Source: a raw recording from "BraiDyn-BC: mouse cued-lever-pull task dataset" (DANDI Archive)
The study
Water-restricted, head-fixed mice learn over 15 sessions to pull a lever with the right forelimb within 1 s of a tone and hold it for a water drop, while the dorsal cortex is imaged.

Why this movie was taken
It is one of many recordings (25 mice) collected to link cortex-wide activity to movement and learning; nobody chose this excerpt for its content. Awake male VGluT1-Cre::Ai162 mouse, training day 5. GCaMP6s in excitatory neurons reports population calcium, not single cells, through intact skull. Olfactory bulbs top, visual cortex bottom, left hemisphere left (orientation not guaranteed). Left panel: blue-excited fluorescence, fixed contrast. Right panel: blue minus violet dF/F (reduces blood-flow signals; some remain on vessels), against each pixel's 25th percentile in the clip, -7.7% (black) to +36.1% (white). 199 frames, 0-59.4 s, 0.3 s each (9 raw frames averaged), so faster events blur. No spatial scale. Tones (0.2 s) 3.8, 18.5, 35.9 s; water 4.2, 18.8, 36.1 s. Pull bouts 4.1-6.3, 9.5-10.2, 13.9-14.7, 18.7-20.6, 22.6-24.5, 27.1-28.7, 31.0-31.8, 36.0-37.8, 40.4-41.2, 43.1-43.7, 46.4-47.0, 48.3-48.8, 51.2-54.4, 55.9, 58.7-59.3 s; licks accompany most.

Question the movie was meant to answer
How does activity across the dorsal cortex vary over time and place, and does it relate to tones, pulls, licking or water?

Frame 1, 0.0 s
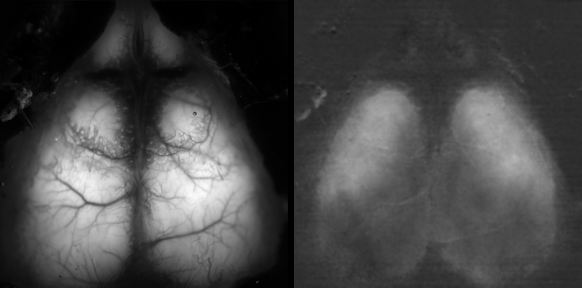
The dorsal cortex of an awake mouse is seen here through intact skull, with the olfactory bulbs in front, the frontal motor areas behind them, the somatosensory cortex to the sides, and the retrosplenial and visual cortex at the back. Excitatory neurons carry GCaMP6s, so each patch of signal pools calcium entering many cell bodies and processes as they fire. The indicator decays over hundreds of milliseconds or more, so the signal trails the spiking. In other work, forelimb pulls and licking engage motor and somatosensory areas of both hemispheres, even when one limb works. The experiment asks whether tone, pull, lick and water each leave a recognizable pattern at this early-to-middle stage of learning.

The cortex is already active, nearly 4 s before the first tone and with no lever pull or lick contact logged. In the dF/F panel, a band from the frontal motor cortex back into the lateral, probably orofacial and forelimb, somatosensory cortex stands about 14-21% above baseline in both hemispheres, while medial limb and posterior cortex stays at 1-7%. This near-symmetry suggests a shared drive. The body-load sensor averages only a tenth of its session mean over the first 2 s, so sustained body movement is unlikely; whisking, small facial movements, or calcium left from activity before the clip remain, and one frame cannot separate these. The thin lines following large vessels are probably residual blood-flow signal.

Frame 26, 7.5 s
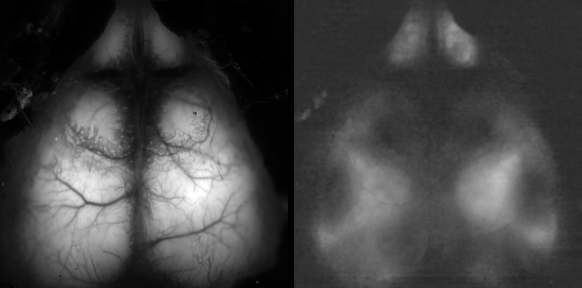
The cortex goes from a frontal and lateral pattern before the tone to a somatosensory one around the pull and drink. The opening band shrinks within about 1 s to anterior frontal cortex, which keeps roughly half its signal. From about 1.5 s a lateral patch in each hemisphere, probably whisker or orofacial somatosensory cortex, brightens; from 2.7 s both regions climb, reaching nearly 20% by 3.3 s, and midline retrosplenial cortex joins at 3.6-3.9 s. The tone did not start this. No lick is logged and the body is almost still, so whisking, arousal or anticipation are likelier than gross movement.

As pulling and licking begin, all dorsal cortex is raised (4.2-4.8 s), the lateral patches most. Frontal signal then falls below baseline while probable limb and trunk somatosensory cortex rises on both sides, peaking around release (22-29% at 6.6 s). Body load over 4-6 s is twice the session average, so limb feedback and postural movement are likely drivers, but licking and reward overlap. The stronger right-hand hemisphere does not fit a simple contralateral right-paw response, although orientation is uncertain.

Now, over 1 s after the pull, somatosensory signal is lower but persists, while the olfactory bulbs are still climbing, perhaps through sniffing; residual blood flow could contribute.

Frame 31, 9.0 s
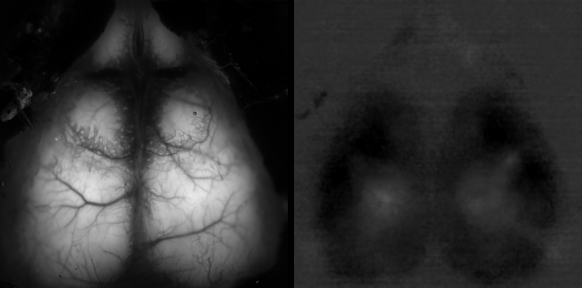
The dorsal cortex is quieting between movements: no pull is logged from 6.3 to 9.5 s, and the shared excitation that accompanied pulling and drinking drains away almost everywhere. Frontal and lateral areas of both hemispheres fall furthest, well below baseline by 9.0 s, and posterior cortex dips more mildly. Less movement-related and arousal drive, with GCaMP6s calcium clearing, would explain this. The dip need not mean active inhibition, since baseline is only each pixel's 25th percentile, and a delayed blood-volume rise that is imperfectly subtracted could deepen it.

The probable limb and trunk somatosensory cortex is the exception, staying slightly above its surroundings. The right-hand patch fades steadily, while a small focus in the left-hand one strengthens slightly from 8.4 s, so the asymmetry reverses. Postural or limb feedback is a guess; preparation for the next pull cannot be tested from one instance.

The olfactory bulbs stop climbing and reach baseline by about 8.7 s, a drop compatible with calcium decay after a sniffing bout, though blood flow is not excluded.

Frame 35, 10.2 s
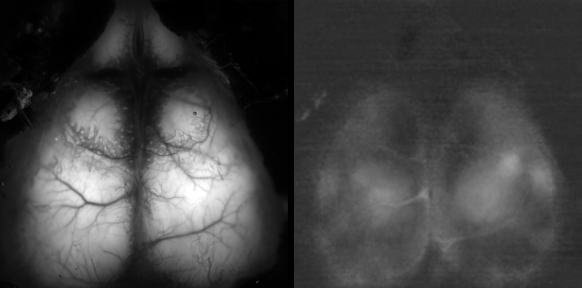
The dorsal cortex re-engages as the mouse pulls without a tone or water. At 9.3 s frontal and lateral areas are still well below baseline. By 9.6 s, just after pull onset, they have largely recovered on both sides, and by 9.9 s most of the cortex is above baseline. This fast, shared rise suggests a common movement or arousal drive onto excitatory neurons.

The probable limb and trunk somatosensory cortex then pulls ahead. The left-hand patch leads at 9.6 s, along with a lateral spot probably in whisker or orofacial cortex, but by 10.2 s the right-hand patch is broader and stronger, with a bright anterolateral focus, perhaps forelimb cortex, and its own lateral spot. Medial frontal cortex slips back after 9.9 s.

Tone and water are therefore not required for this somatosensory pattern. Limb feedback fits, but lick contacts span almost the whole pull (9.6-10.2 s), so orofacial drive probably contributes, especially to the lateral spots. The sharp vessel lines are probably residual blood signal, since the brain hardly shifts in the image here. The olfactory bulbs dip and partly recover.

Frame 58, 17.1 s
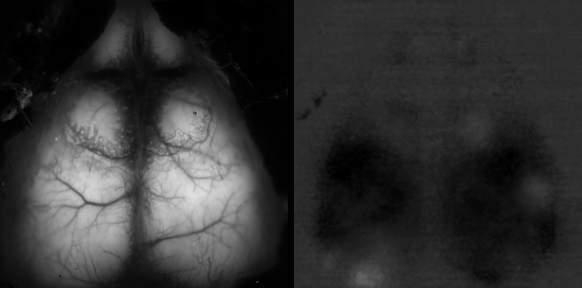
The dorsal cortex completes another activity cycle around an uncued, unrewarded pull. After the previous pull, probable limb and trunk somatosensory cortex stays active at 11.4 s, with a strong right-hand lateral spot and raised olfactory bulbs, before activity falls below baseline by 12.6 s, deepest anterolaterally.

From 12.9 s, a second before the next pull, paired medial frontal foci rise to about 4-6% while lateral and limb cortex stays deeply low. The body-load sensor is nearly still over 12-14 s and no lick is logged, so preparation or arousal is a likelier cause than gross movement. At 13.8 s, around pull onset, the rise covers frontal motor and midline retrosplenial cortex on both sides, with limb somatosensory cortex only just back at baseline. The lateral spots peak at 14.1-14.4 s, as licking starts. By 14.7 s, as the pull ends, nearly all dorsal cortex is raised, somatosensory and posterior areas most. This order resembles the first trial and fits frontal preparation or arousal followed by limb feedback.

The bulbs stay raised at 15.9 s as cortex quiets; repeated post-pull rises suggest sniffing, with blood flow still possible. By 17.1 s, lateral cortex is deeply low again, while a small focus in left-hand, probably visual, cortex is active: quieting is not uniform.

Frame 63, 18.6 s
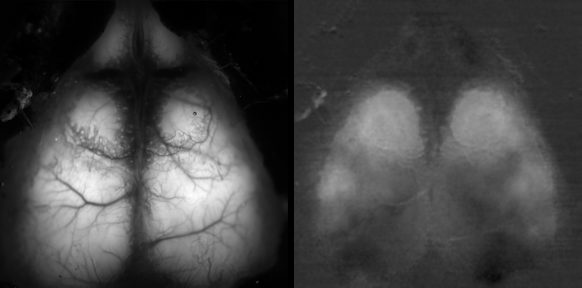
The frontal motor cortex activates before both tone and pull, and the rest of the cortex then joins as the mouse responds. At 17.4 s, paired medial frontal patches and midline retrosplenial cortex rise while lateral somatosensory cortex remains deeply low. Between 17.7 and 18.0 s, activity spreads across frontal motor cortex on both sides, then roughly holds until 18.3 s. As in the previous cycle, this frontal rise precedes the logged pull, the medial patches by about 1.3 s and the wider frontal area by about 0.7 s. It also starts 1.1 s before the tone, which cannot have caused it. No lick is logged and body load over 16-18 s is a tenth of average, so preparation, anticipation or arousal fit better than gross movement, though whisking is not excluded.

At 18.6 s, frontal cortex jumps further and lateral patches, probably whisker or orofacial cortex, brighten in both hemispheres. Tone, pull onset, first licks and water fall within or near this averaging window, so their contributions cannot be separated. Probable limb and trunk somatosensory cortex recovers but still trails frontal cortex, consistent with feedback that has yet to build. Posterior visual areas remain low, and the left-hand focus there has faded.

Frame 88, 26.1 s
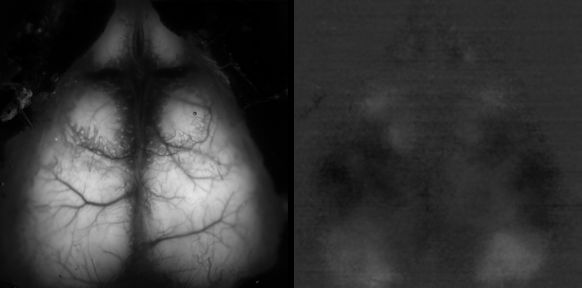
The dorsal cortex runs through two pull cycles, one rewarded and one uncued, with much the same sequence. As licking starts on the rewarded pull (18.9-19.2 s), frontal and lateral, probably orofacial or whisker, cortex lead a cortex-wide rise. By 20.4 s frontal motor activity has collapsed while probable limb and trunk somatosensory cortex climbs, stronger in the right-hand hemisphere. At 21.0 s, just after release, this region peaks (22-30%), and the olfactory bulbs are raised too. It fades by 22.2 s, returns during the second pull (23.7 s), and is still strong at 24.9 s, again after release. Body load is above average from 20 to 26 s, so limb and postural feedback fits, with slow calcium decay; a fresh water drop is not needed.

Frontal cortex is at or below baseline at 22.2 s, 0.4 s before the second pull, so the long frontal lead seen earlier is not constant. The lateral spots are up in both cycles during licking, then fade once it stops, leaving a dark patch, probably whisker cortex, beside still-active limb cortex. The drives to the two regions therefore differ.

By 26.1 s lateral cortex is below baseline, while posterior, probably visual, cortex is mildly active in both hemispheres and small frontal foci reappear. Visual input or spontaneous activity are guesses.

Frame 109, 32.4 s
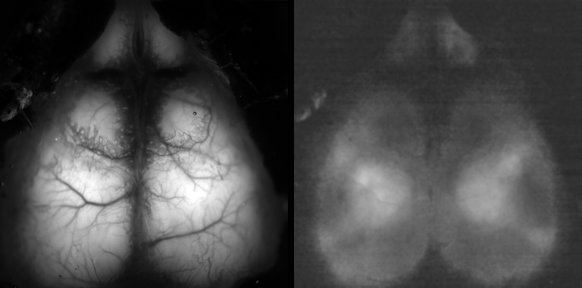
The dorsal cortex repeats its cycle through two more uncued, unrewarded pulls, which strengthens the link to movement rather than tone or water. Around the first pull's onset (27.0 s), frontal motor cortex is active on both sides while lateral somatosensory cortex is deeply low; averaging cannot show which came first.

Mid-pull, limb somatosensory cortex rises together with a lateral spot in each hemisphere. The spots peak at 27.6 s (16-19%), within the lick bout (27.3-28.2 s), and halve by 28.5 s, before the lever is released. By 29.4 s, after release, limb cortex is stronger, near 20%, with an active band around the now dark lateral patch. The lateral drive thus ends with licking rather than pulling, which favours orofacial input or whisking coupled to licking. Body load is high over 28-30 s, so continuing body movement can sustain limb feedback.

Frontal and lateral cortex are deeply low by 30.3-30.6 s, then rise diffusely with the next pull (31.2 s). By 32.4 s, limb cortex dominates again, with the left-hand patch at least as strong as the right, arguing against a fixed side bias. The olfactory bulbs again rise around each release, the first time slightly before it; sniffing remains a guess.

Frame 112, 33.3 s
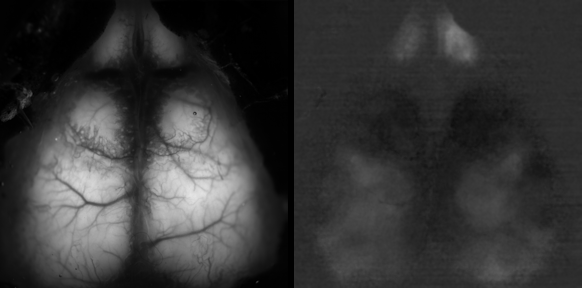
The dorsal cortex shuts down its post-pull activity, with no new pull, lick, tone or water logged. At 32.7 s, 0.9 s after release, medial limb and trunk cortex has begun to dim, while the anterolateral band, probably forelimb cortex, holds on both sides and the olfactory bulbs climb sharply. Between 32.7 and 33.3 s the signal falls nearly everywhere. Frontal motor cortex drops below baseline, while limb somatosensory and posterior cortex keep a weak signal, including a small focus in right-hand, probably visual, cortex.

Loss of a shared movement or arousal drive probably underlies the fall. Body load over 32-34 s is above average although the lever is free, so limb cortex may have been held up after release by body movement that then stops. The drop is quick for GCaMP6s, and imperfect blood correction may exaggerate it. Debris outside the brain dims too, but it follows the cortex without delay and the image barely shifts, as expected if it scatters light from the cortex.

The bulbs outlast the cortex, the right-hand one staying strongest. This weakens a single brain-wide signal as the explanation; sniffing after release remains a guess.

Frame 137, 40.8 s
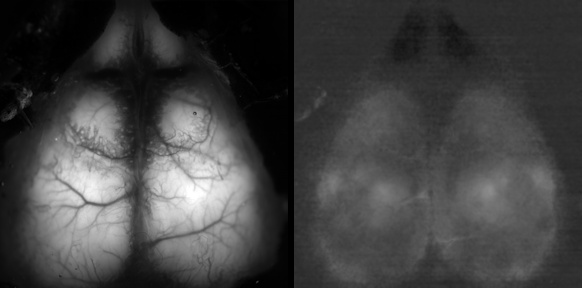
The dorsal cortex runs its rewarded cycle a third time, with frontal motor cortex again active before the tone, but fitfully. It rises in both hemispheres by 34.5 s, 1.4 s before the tone; at 34.8 s the rise briefly includes lateral cortex; by 35.4 s it has sunk to 2-4%; and at 35.7 s anterolateral frontal cortex climbs anew while limb somatosensory and posterior cortex sink deeply. Body load over 34-36 s is low and no lick is logged, so arousal, whisking or anticipation are likelier than gross movement. At 39.6 s, 0.8 s before an uncued pull, frontal cortex is well below baseline, so an early frontal rise is not part of every pull.

Mid-pull, limb cortex and lateral, probably orofacial or whisker, spots are active. By 38.4 s, after release and after licking ends (37.9 s), limb cortex stays strong on both sides while those spots drop out, as at 29.4 s. Nearly everything quiets by 39.6 s, then the next pull raises the whole cortex modestly.

The olfactory bulbs are already weakly raised mid-pull at 37.2 s, so their rise is not strictly post-release; at 40.8 s they fall below baseline while cortex rises, further evidence against one brain-wide signal.

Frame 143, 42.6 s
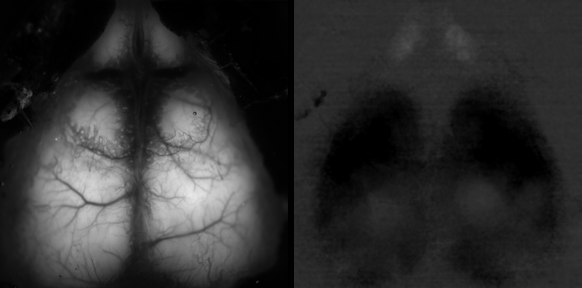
The dorsal cortex passes from pulling to deep quiet within about 1.5 s, resolving the post-release sequence more finely. As the pull and the lick bout end (41.1-41.2 s), frontal motor activity is already waning, while limb somatosensory cortex and the lateral, probably orofacial or whisker, spots stay active in both hemispheres. By 41.4 s those spots have largely dropped out, yet limb cortex has strengthened into a band reaching anterolaterally. The lateral drive therefore ends close to release and to the last lick, which coincide here, and limb drive outlasts it, perhaps through postural feedback, though calcium decay contributes.

The olfactory bulbs climb from below baseline to a peak at 41.7-42.0 s, the right-hand one leading, and remain raised as cortex falls.

Between 41.7 and 42.6 s shared excitation collapses, leaving a weak right-hand limb patch. Blood-correction error may exaggerate this. Frontal cortex is deeply low 0.5 s before the next uncued pull, so a long frontal build-up is again not required for pulling.

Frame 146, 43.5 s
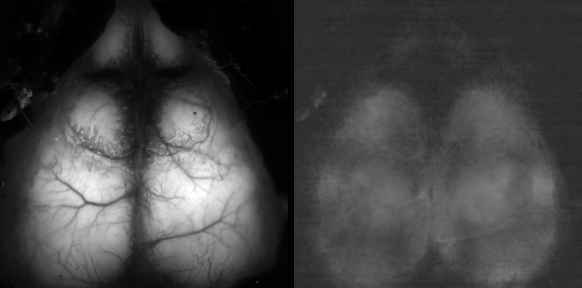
The dorsal cortex re-engages for a short uncued, unrewarded pull (43.1-43.7 s), and frontal motor cortex leads briefly. By 42.9 s, frontal and medial areas have recovered to near baseline in both hemispheres, while anterolateral cortex, probably forelimb and orofacial, stays deeply low. Around pull onset (43.2 s), paired frontal patches are clearly active, with a right-hand lateral, probably whisker, spot; limb and trunk cortex is only weakly raised. By 43.5 s, limb cortex has caught up, the left-hand lateral spot has joined, and posterior cortex is raised too.

This refines the last note: a long frontal build-up is absent, but recovery seems to begin around pull onset or just before it, compatible with a short preparatory or arousal drive followed by limb feedback. Averaging leaves the lead uncertain, and lick contacts span 43.2-43.7 s, so orofacial drive cannot be separated here. Debris outside the brain brightens with the cortex, more likely as scattered cortical light than as motion, since the image barely shifts. The olfactory bulbs return to near baseline as cortex rises, again following their own course.

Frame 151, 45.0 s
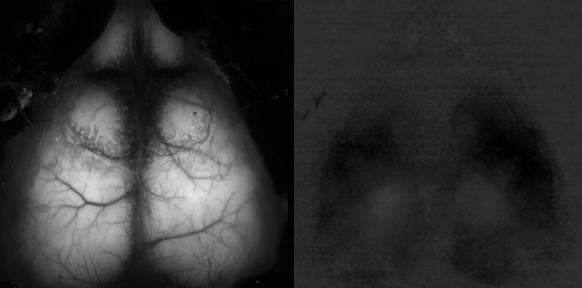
The dorsal cortex completes the cycle of this short pull: even 0.6 s of pulling is followed by a limb response and then deep quiet, though the response, about 15%, is smaller than the 20-30% after longer bouts, in keeping with below-average body load. Limb and trunk somatosensory cortex peaks on both sides around 43.8-44.1 s, just after release, with the right-hand patch slightly stronger. The right-hand lateral, probably orofacial or whisker, spot is lost by 44.1 s, after the last lick at 43.7 s, and the left-hand one lingers faintly, so the drop-out is not strictly symmetric. Medial frontal cortex wanes first, compatible with frontal drive mainly at initiation and limb feedback later, although calcium decay prolongs the limb signal.

The olfactory bulbs emerge at 44.1 s, right-hand first, are clearest around 44.4 s and return near baseline by 45.0 s. They rise while cortex dims, so they are not simply repeating the cortical signal; brief sniffing remains a guess.

By 45.0 s anterolateral, probably forelimb and orofacial, cortex is deeply low, while medial frontal cortex stays closer to baseline and weak limb foci persist. The quieting is regionally graded, probably as movement drive withdraws, though blood-correction error may deepen it.

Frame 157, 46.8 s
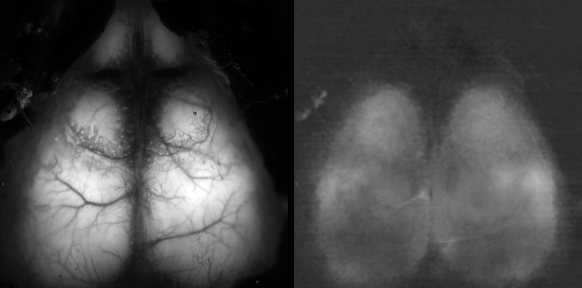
The frontal motor cortex builds up through a clear sequence before an uncued pull (46.4-47.0 s). Activity appears by 45.6 s, about 0.8 s ahead, in anterolateral frontal cortex of both hemispheres with a thin extension along the lateral edge. By 46.2 s it has extended into posteromedial frontal cortex, so that the whole frontal area is active, joined by weak midline retrosplenial signal and lateral, probably whisker, spots, while limb cortex stays low. No lick is logged until 46.5 s, so preparation, whisking or arousal are likelier drivers than licking itself. In other work planned licking depends on anterolateral motor cortex [PMC10620095], and motor cortex can activate before self-initiated limb movement [PMC9671502]; either role is a guess here.

From 46.5 s, as pulling and licking begin, excitation spreads, and by 46.8 s limb and posterior cortex have risen while lateral cortex is strongest. Vessels brighten only in this later phase, probably as residual blood signal. The olfactory bulbs stay slightly low.

A comparable pause preceded the 40.4 s pull, yet frontal cortex was low 0.8 s before it, so pause length alone does not set the build-up.

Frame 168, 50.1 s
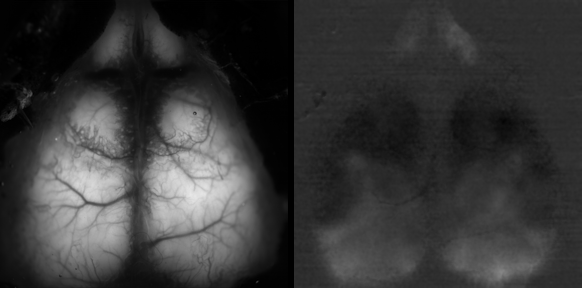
The dorsal cortex runs two uncued pulls together into one long somatosensory response, and the second pull separates pulling from licking. After the first release, limb and trunk cortex is strongly active on both sides at 47.4 s, with a right-hand anterolateral focus, probably forelimb cortex, that fades by 48.0 s. The second pull (48.3-48.8 s) arrives before this activity clears and has no logged lick. Frontal motor cortex is near or below baseline through it, and the lateral, probably orofacial or whisker, spots stay dark (near 0%) beside strong limb cortex. Earlier pulls with licks raised both, so licking or its orofacial movements may contribute much of that rise, though one pull cannot settle it. Limb cortex holds at 15-17% and rises again to 18-19% by 48.9 s; body load is above average, so continuing limb or postural feedback fits, with calcium carry-over contributing.

Posterolateral cortex, perhaps auditory or lateral visual, is active in both hemispheres without a tone. By 50.1 s frontal, lateral and limb areas have quieted, but posterior, probably visual, cortex remains moderately active; visual input or arousal could sustain it. The olfactory bulbs stay weakly raised across the second pull, so their signal is not tied to release alone.

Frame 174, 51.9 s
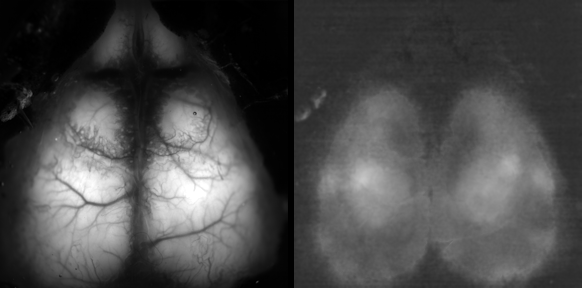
The dorsal cortex goes from deep quiet into a long, uncued pull bout (51.2-54.4 s), again with frontal motor cortex leading. At 50.4 s frontal and anterolateral areas are far below baseline. Frontal cortex begins recovering by 50.7 s, and by 51.0 s paired patches are active while limb and lateral cortex stay low. That start precedes the logged onset and the first lick (51.3 s), compatible with preparation, arousal or small unlogged movements. Excitation then spreads across both hemispheres by 51.3 s. Limb cortex and the lateral, probably orofacial or whisker, spots strengthen by 51.6 s, within the lick bout (51.3-51.8 s).

By 51.9 s limb cortex dominates, with bright anterolateral foci, probably forelimb. Medial frontal cortex has begun to wane but anterolateral frontal cortex stays raised, perhaps through the licking. Since the bout continues, medial frontal waning need not mark the end of pulling; it may reflect drive for initiation.

A right-hand, probably visual, focus persists through the quiet, while the bulbs dip as frontal cortex rises.

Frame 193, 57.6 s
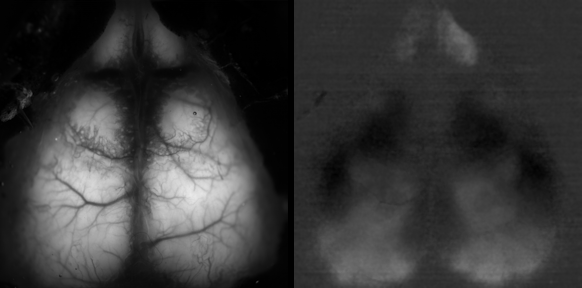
The limb and trunk somatosensory cortex sustains its strongest response so far, and this bout pulls licking and pulling apart. Licking stops at 51.8 s while the lever stays pulled until 54.4 s; frontal motor cortex and the lateral, probably orofacial or whisker, spots fade by 53.1 s, yet limb cortex keeps rising to at least 35% near 54.3 s, left-hand patch clearly stronger. When a lick bout follows release (54.7-55.1 s), the lateral spots return (right about 26%) and frontal cortex recovers to 8-10%. The lateral spots thus follow the licks, while limb cortex does not. By 54.9 s the hemispheres match; the temporary asymmetry could reflect the right forelimb if orientation holds.

The brief pull at 55.9 s has no logged lick, and lateral and anterolateral frontal cortex fades through it. Limb cortex stays above 30% until 56.4 s. Body load is highest over 54-58 s, 2.5-2.8 times average, so postural and limb movement after release fits, with calcium accumulating.

Posterior and posterolateral cortex strengthen at 55.2-56.7 s, perhaps through arousal or visual input. By 57.6 s limb activity has collapsed and frontal and lateral areas are deeply low, while probable visual cortex stays mildly active. The olfactory bulbs peak near 56.4-56.7 s (about 16-23%), also when body load is highest; sniffing or residual blood signal could explain it.

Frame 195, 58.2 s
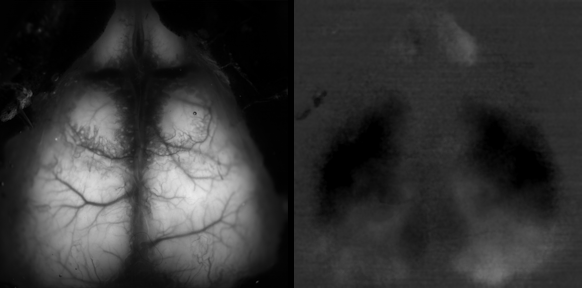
The dorsal cortex sinks into its deep quiet between pulls, and the loss now reaches somatosensory and posterior areas. At 57.6 s the low zones in frontal and lateral cortex were still separate. By 58.2 s the tissue between them, probably forelimb cortex, has dropped too, leaving one deeply low anterolateral band in each hemisphere. Medial frontal and retrosplenial cortex barely change, so a uniform correction error cannot explain the fall. Withdrawal of movement drive, with calcium still clearing from the long pull, is more likely, although a delayed blood-volume rise could deepen it.

Probable visual cortex fades in the left-hand hemisphere, while the right-hand one keeps a posterior focus, as it did before the 51.2 s bout. Local visual or spontaneous activity is a guess. The olfactory bulbs wane together, the right-hand one lasting longer.

The next pull is 0.5 s away, yet frontal motor cortex shows no build-up, so an early frontal lead again proves optional.

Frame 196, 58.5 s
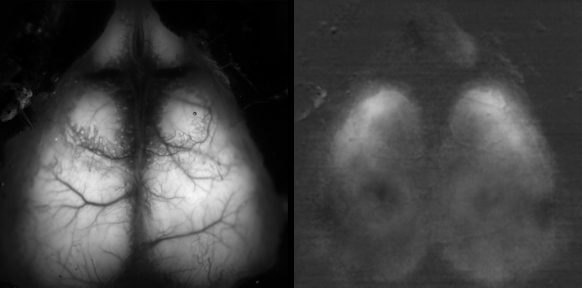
The anterolateral frontal cortex switches from deep quiet to strong activity within one 0.3 s step, from about 5% below to 21% above baseline in both hemispheres, around the onset of the uncued pull logged at 58.7 s. The active tissue forms an arc from anterior frontal cortex back along the lateral edge, probably into orofacial and forelimb cortex, and includes much of the band that was lowest at 58.2 s. Medial frontal cortex rises less. This resembles the early pattern at 45.6 s. The first lick contact comes at 58.8 s, so tongue and jaw movement toward the spout may contribute alongside pull preparation; averaging cannot fix the order.

Limb and trunk somatosensory cortex recovers only to a modest level, with a low focus in each hemisphere, deeper in the left-hand one, as expected if limb feedback has yet to build. The last note's lack of build-up now means a short or absent lead, not an absent frontal response. The image barely shifts and the rise is regional, so neuronal drive is more likely than motion; debris brightening probably reflects scattered cortical light. The olfactory bulbs do not share it; only the right-hand one stays weakly raised.

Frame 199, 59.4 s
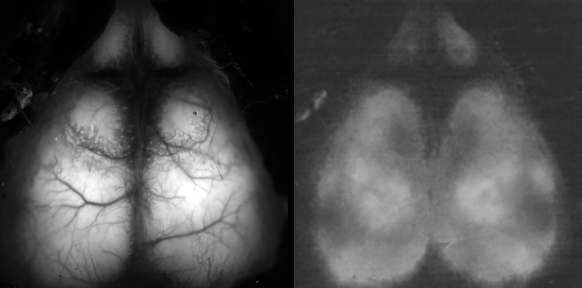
The dorsal cortex moves from frontal toward somatosensory activity during this last uncued, unrewarded pull (58.7-59.3 s), though the clip ends before the handover is complete. By 58.8 s excitation has spread through both hemispheres, including retrosplenial and posterior cortex, while the left-hand limb area keeps a low focus. Limb and trunk cortex fills in by 59.1 s and is strongest by 59.4 s (about 20%, brightest in the right-hand hemisphere), while anterolateral frontal activity has eased from 21 to 15% and medial frontal cortex sinks to a local low. Limb feedback following motor or orofacial drive fits this order. Debris brightens with the first spread, probably as scattered cortical light.

The right-hand lateral, probably orofacial or whisker, spot is clear through the lick bout (58.8-59.3 s), in line with the link to licking. The olfactory bulbs rise late, the right-hand one ahead.

Across the clip, this sequence recurs with and without tone or water, so it tracks movement more closely than either. Where licking and pulling separated (48.3-55.9 s), frontal and lateral activity went with licks, whereas limb cortex outlasted both and was largest when body load was highest. Whisking and posture would need their own traces.

